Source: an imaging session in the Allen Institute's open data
# Inhibition in a resting mouse's visual cortex sinks under strong gratings and rings at 5 Hz when slow ones stop

A slow, high-contrast grating drifts in front of a motionless mouse for two seconds and then disappears. In the primary visual cortex, the inhibitory network dips and surges at five cycles per second, usually two or three times over. In this session it did so on three such trials out of four. It almost never did so after a faint grating, after a fast one, or while the mouse was moving.

The ringing came with a second surprise. Inhibition is usually expected to grow with the strength of a stimulus. Here most inhibitory neurons were more active in front of a blank grey screen than during a sustained strong grating, and the faster the grating drifted, the lower they sank. Only about one cell in seven increased its sustained activity with contrast.

## The circuit and the experiment

Cortical inhibition comes from several families of neurons. Parvalbumin (PV) cells inhibit the bodies of excitatory neurons and closely follow local activity. Somatostatin (SST) cells inhibit dendrites and favour large, strong stimuli. VIP cells inhibit SST cells and are inhibited by them in turn. Layer 1, at the surface, has its own interneurons, which lie among axons arriving from distant parts of the brain.

This male mouse, five and a half months old, carried the fast calcium indicator jGCaMP8s in inhibitory neurons of all families. The recording followed 480 of them for an hour, in eight planes from 34 to 312 µm deep, each 400 µm across. That spans layer 1 and layer 2/3 and approaches layer 4. The cells carry no family labels here, and excitatory neurons were invisible. The neuropil, the mesh of fine processes between cell bodies, therefore also reports mainly on inhibitory cells. Each plane was sampled about 11 times a second, but four pairs of planes were visited in turn, so a signal they share can be followed at 43 samples a second.

The mouse had no task. It saw 1,091 gratings drifting in eight directions, each for two seconds with one second of grey between. Some blocks varied contrast from 5% to 80% at a drift rate of 1 Hz. Others varied drift rate from 1 to 15 Hz at 80% contrast. Both kinds ran once before and once after six minutes of plain grey. The logged stimulus times were 20 seconds early, leaving latencies uncertain by some tens of milliseconds, and the stimulus labels were partly reconstructed from the responses.

The mouse mostly rested, walking slowly or fidgeting on its wheel about 15% of the time. Results refer to the 733 trials on which it was still, unless movement is mentioned. Activity is given as ΔF/F, the percentage by which a cell's fluorescence exceeds its own baseline.

## The end of a slow grating sets the network ringing

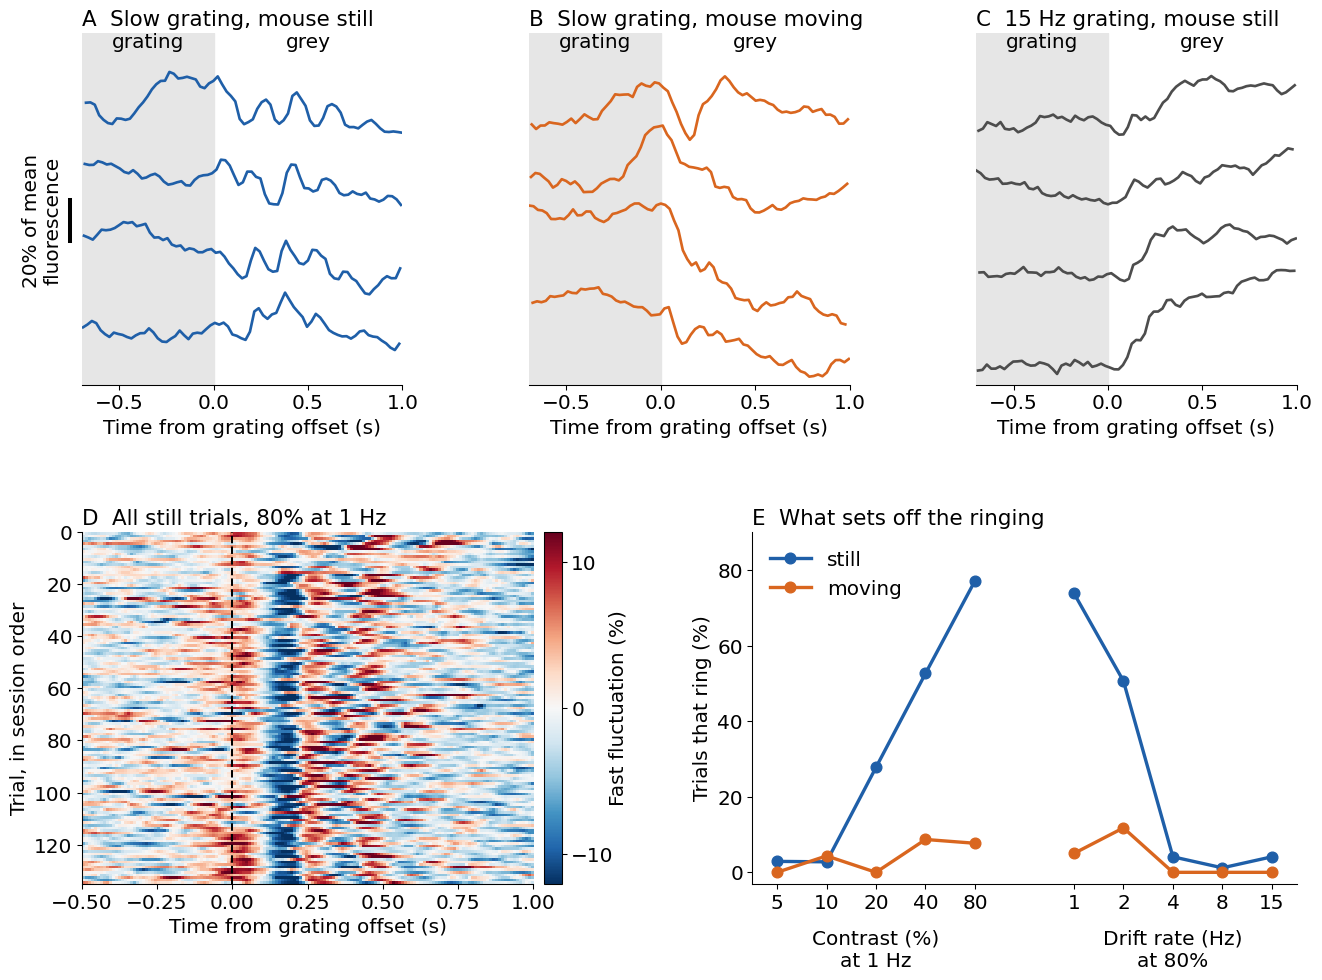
Panels A to C show single trials of neuropil fluorescence from the four deeper planes. After an 80% grating at 1 Hz vanished, the signal fell to a trough at about 0.17 s and rebounded to a peak at about 0.27 s. The median frequency was 5.0 Hz, with the middle half of bouts between about 4.5 and 5.5 Hz. The swing was large, about 20% of mean fluorescence. The first trough kept nearly the same time from trial to trial, while later cycles drifted out of step (D).

A trial counts as ringing if its rhythm exceeded that of 99% of the long grey period. By that measure, 102 of 135 strong, slow gratings were followed by ringing (76%), and about two thirds of these bouts had a clear second peak. The share that rang was 53% at 40% contrast, 28% at 20% contrast and 3% at lower contrasts. Drift rate mattered as much: 51% at 2 Hz, but only 3% at 4 to 15 Hz (E). The rhythm belonged mainly to the offset, appearing on just 10% of the strong, slow trials while the grating was still on. Direction made no detectable difference, and ringing was common in all four blocks (70% to 81%).

Movement as the grating ended nearly abolished it, leaving 3 of 46 trials. Yet deepening rest did not favour it. Ringing followed 90% of strong, slow gratings shown within five seconds of a movement, and 71% of those shown after more than 15 seconds of stillness.

Cell bodies took part. Up to half of the cells followed the rhythm. Even with the whole surrounding neuropil signal subtracted, 133 cells rose and fell with it and only four went against it. Shaking of the brain would be expected to brighten some cells and dim others, and to worsen with movement. The rhythm appeared in every plane and was about four times larger in the deepest neuropil than in the shallowest, although slower signals also doubled over that range.

Electrical recordings have described bouts at 3 to 5 Hz in mouse visual cortex that weaken visual responses (Einstein et al., 2017), and have tied such rhythms to the loop between thalamus and cortex (Nestvogel and McCormick, 2022). Familiar stimuli evoke them more readily (Gao et al., 2021). This is probably the same rhythm, seen through inhibitory cells, although it has also been reported in aroused or moving mice. A plausible mechanism is that the sudden loss of drive hyperpolarises thalamic neurons, which then fire a few rebound bursts. The growth with depth fits an origin in the input layer, but the thalamus was not recorded.

## Strong gratings lower most inhibitory activity

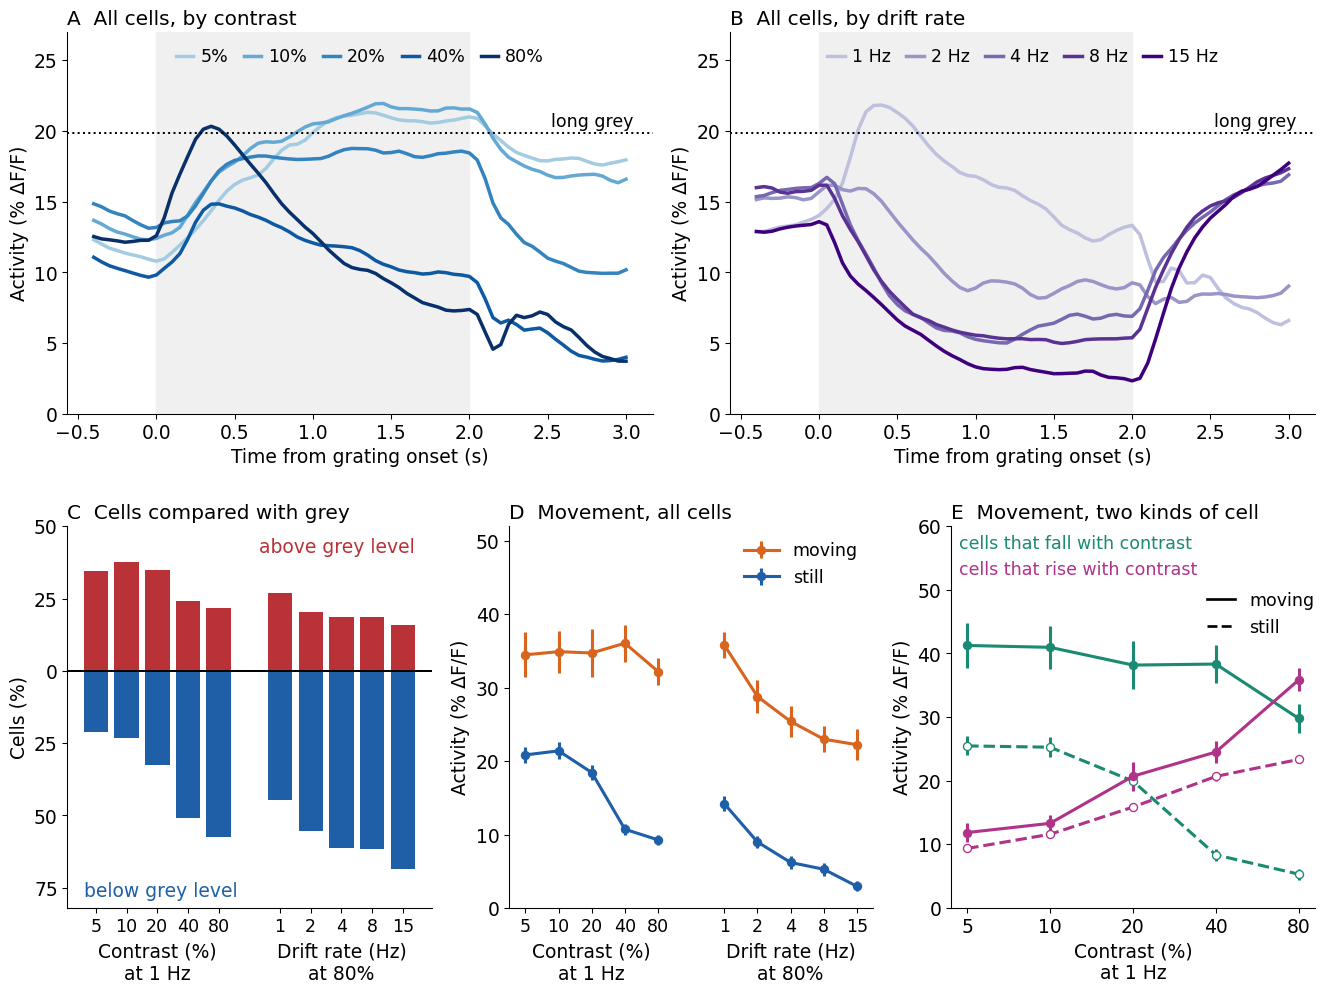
During the long grey period the average cell sat at 20% ΔF/F. In the last second of a 5% grating it was at much the same level, 21%. At 80% contrast it was down to 9% (A). In the drift-rate blocks that same grating gave 14%, and faster drift lowered this to 3% at 15 Hz (B). At 15 Hz, 69% of cells were significantly below their grey level and 16% were above it (C).

Slow gratings did excite at first. At 80% contrast, 62% of cells rose within about half a second, and the population peaked near its long grey level at 0.35 to 0.4 s before sagging. Fast gratings gave no such swell. At 8 to 15 Hz, 73% of cells were already suppressed in that early period.

Both declines appeared in each half of the session. They were also present in uncorrected fluorescence, where the median cell was 17% dimmer during a 15 Hz grating than on grey. They are therefore not products of drift or of neuropil correction.

With gratings lasting half a second, Bugeon et al. (2022) found most inhibitory families predominantly excited. That agrees with the first half-second of the slow gratings here, but not with what followed. One explanation is that the whole local network winds down. Large, sustained patterns engage adaptation and surround suppression, and interneurons that live on local excitation lose their drive when excitatory cells quieten. Direct inhibition by the minority of driven cells may add to this. Lower inhibitory activity thus need not mean that excitatory cells were set free.

## Slow and fast gratings leave opposite aftermaths

Cells recovered quickly from the deep suppression caused by fast drift. Within a second of the end of an 8 or 15 Hz grating, the population climbed from 4% to 16%, and 71% of cells rose significantly. After a strong 1 Hz grating it fell further, from 10% to 6%, and 53% of cells declined. The two sets of curves cross in panel B.

The depression left by slow gratings was long. After a grating of 40% or 80% contrast, the next trial began 13 percentage points lower than after a faint one. It was still 5 points lower as that next grating ended, three seconds after the cause had gone. A sluggish indicator cannot easily explain this, since the same cells recovered so fast after rapid drift.

One second of grey was therefore not a return to rest. Compared with the moment before onset, 70% of cells seemed to be excited by a 5% grating, with a mean rise of 9 points. But activity also rose by 4 to 5 points on the 20 or so trials when no grating appeared. Perhaps half of the apparent response to faint gratings was recovery from the previous one.

One guess is that fast drift holds activity down only while it is present, whereas slow drift adapts the pathway, perhaps by depressing synapses. Its removal would then leave a deficit of drive, which could also start the ringing. Low activity alone does not start it. Among trials that ended at similar activity levels, 82% of strong, slow gratings rang and 4% of fast ones did.

## Movement weakens one suppression and leaves the other

When the mouse moved, 89% of cells became more active than on still trials with the same stimulus, and 1% became less active. This general rise is well known (Pakan et al., 2016). More telling is how it changed the effect of contrast (panels D and E above).

In the still mouse, going from faint gratings (5–10%) to strong ones (40–80%) halved average activity, from 21% to 10%. In the moving mouse both gave about 34%, on 53 and 48 trials with similar wheel speeds. That flat average hid two opposing trends. Cells that fell with contrast at rest, from 25% to 7%, still fell during movement, but only from 41% to 34%. Cells that rose at rest, from 11% to 22%, now rose further, from 13% to 31%. Suppression by fast drift kept its size: activity in the moving mouse fell from 36% at 1 Hz to 23% at 8 to 15 Hz.

The two suppressions may thus have partly different causes. A cell's dependence on contrast said almost nothing about its dependence on drift rate (correlation −0.06), although each was highly repeatable between session halves (about 0.9). Yet they largely struck the same cells: 82% of those that fell with contrast were also below their grey level at 15 Hz. Arousal may keep the thalamus and cortex responding steadily to a slow grating, reducing both the sag and the ringing. The loss at high drift rates may instead reflect limits on the speeds this pathway can follow.

## A blank-screen majority and a contrast-driven minority

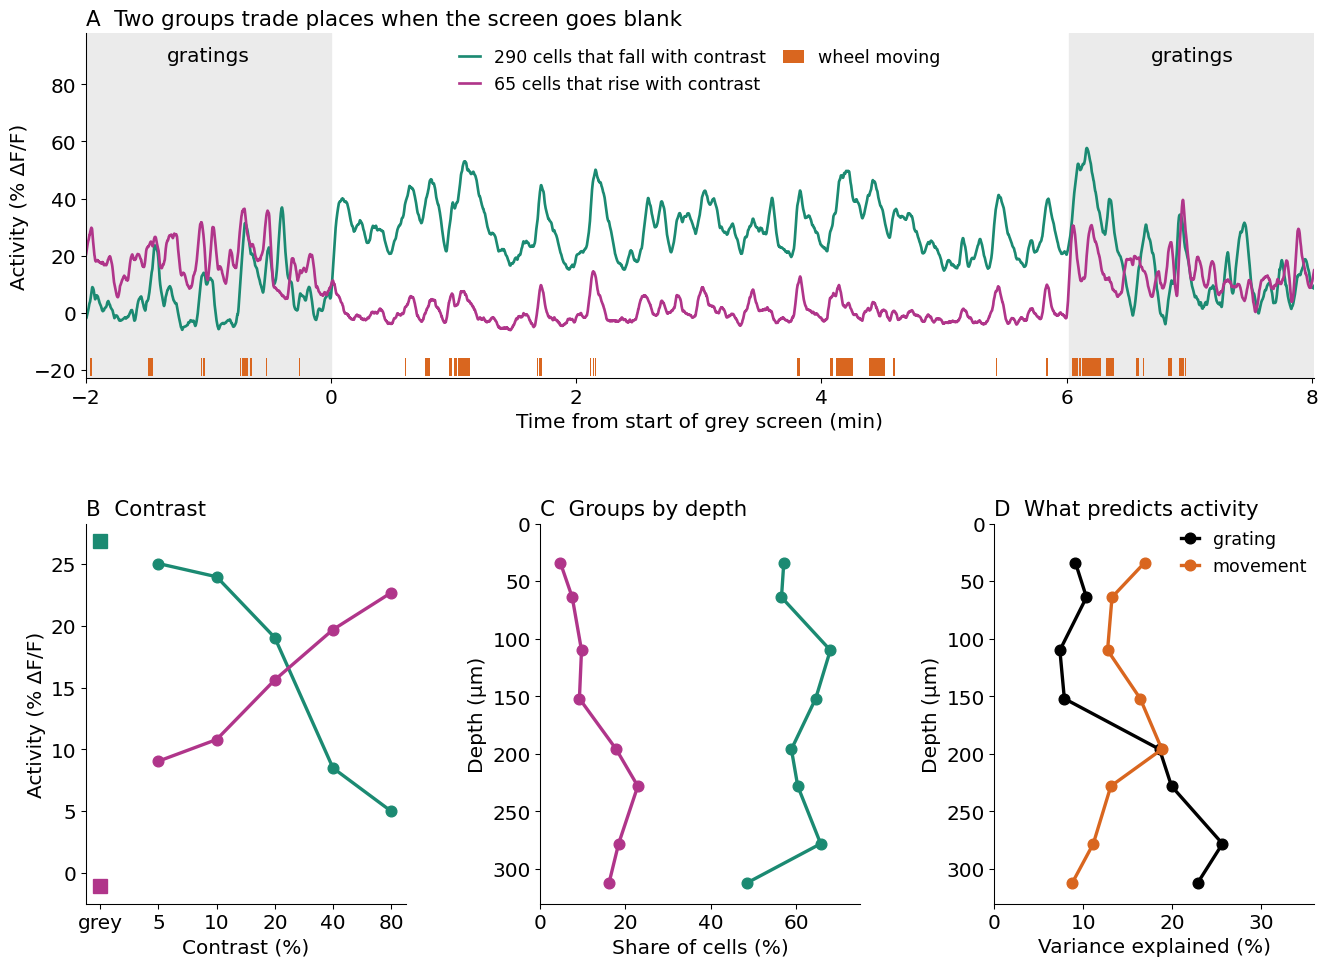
Over the whole grating, activity fell significantly with contrast in 290 cells (60%) and rose in 65 (14%). These are the two sides of a continuous range, and the fall took time: in the first half-second or so, fewer than one cell in ten showed it. The groups were stable. Of cells classified from the first half of the session alone, at least 95% in each group kept their sign in the second.

The long grey period, which played no part in defining the groups, separated them sharply (A). Within a few seconds of the last grating, the majority rose to a high level and stayed there for six minutes, averaging 27% while the mouse was still. The minority dropped to baseline. Their contrast curves were mirror images, crossing a little above 20% contrast (B). The minority was sensitive, reaching 9% ΔF/F for the faintest grating and 23% for the strongest.

The groups differed in other ways. At high contrast, 91% of the minority distinguished among drift directions, against 44% of the majority. The ringing was carried mainly by the majority. With all neuropil signal removed, 102 of its 290 cells followed the rhythm, against 2 of the 65. The ordinary, milder correction gave a smaller gap, 58% against 28%, and slower calcium signals in the minority could hide a rhythm.

Using similar gratings in genetically identified cells, Millman et al. (2020) found that VIP cells prefer low contrast and SST cells high contrast, with a changeover near 20%. The minority here resembles SST cells. It was also scarce in layer 1, making up 6% of cells there and 19% below 210 µm (C). The majority, however, is too large and widespread to be VIP cells alone, at 49% to 68% of every plane. It may include layer 1 interneurons and PV cells. VIP cells prefer faint front-to-back motion, mainly during running. The majority did not single out that direction at rest, but the few moving trials hinted at such a preference. All these identities are guesses.

## Depth matters more than sideways distance

The balance between vision and behaviour reversed with depth (panel D above). Down to 152 µm, movement predicted 15% of the median cell's variation across held-out trials, and the grating predicted 8%. At 278 to 312 µm, the grating predicted 25% and movement 10%. This fits the known wiring, in which visual input from the thalamus is densest in the middle layers and superficial interneurons receive much long-range and modulatory input.

Across the imaged patch, a single shared fluctuation accounted for 35% of the variation not due to the stimulus. It moved 97% of cells in the same direction and correlated with wheel movement at 0.62. Cells in different but nearby planes fluctuated together with a correlation of 0.33 when less than 50 µm apart sideways, and 0.30 when more than 300 µm apart. That small local excess was reliable, but neighbours were no more alike in their preferences for contrast and drift rate than distant cells were. Cells with opposite preferences lie intermingled under a common drive, probably related to arousal. No pupil record was available to test that.

## Fast gratings partly spare one axis and begin with a brief volley

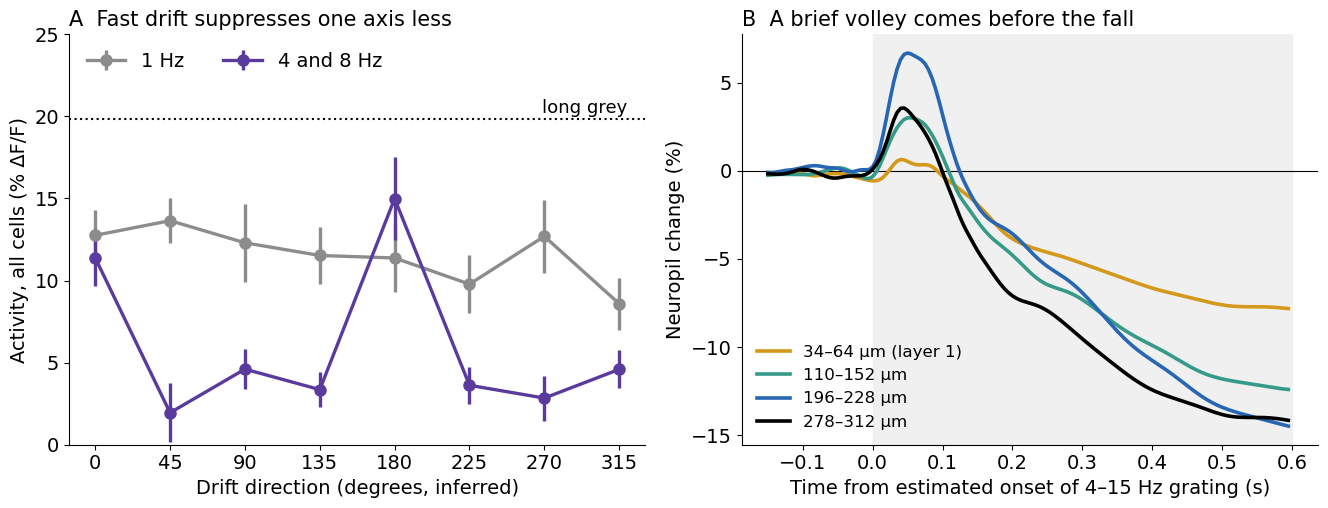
At 4 and 8 Hz, two opposite drift directions caused only about half the usual suppression (A). Along that axis the population fell to 13%, against 3.5% for the other six directions and 20% on long grey. The bias was significant in 192 cells, with only 11 opposed. It appeared at every depth and in both halves of the session. It was absent at 1 and 2 Hz and uncertain at 15 Hz and in the moving mouse.

If the directions were numbered in the usual way, this axis is horizontal motion. At 100 to 200 degrees per second, this is the kind of image motion that a quick turn of the head would produce. The interneurons may be pooling excitatory inputs that favour fast horizontal motion. Eye movements provoked by such gratings are an untested alternative.

Even gratings that ended in suppression began with a short volley in the neuropil (B). It peaked 50 to 60 ms after it began and gave way to suppression within 150 ms. It reached 7% at 196 to 228 µm, 4% in the deepest planes and at most 1% in layer 1. Slow gratings showed the same order. The neuropil at 196 to 228 µm reached half its peak about 100 ms before layer 1, and the deepest neuropil about 35 ms before. The volley may reflect feedforward excitation of fast interneurons, although it was detectable in only 8% of cell bodies. It shows that a fast grating does reach this circuit, which answers briefly before it sinks.

## What the session suggests

In this one resting mouse, upper-layer inhibition was high by default. Sustained strong patterns shifted activity away from a broad, weakly selective majority and towards a small, selective minority. Slow patterns left the majority depressed for seconds and set it ringing. Movement nearly abolished the ringing and weakened the fall with contrast. Whether the ringing reflects this animal's familiarity with gratings, and which molecular cell types carry it, cannot be settled from a single session.

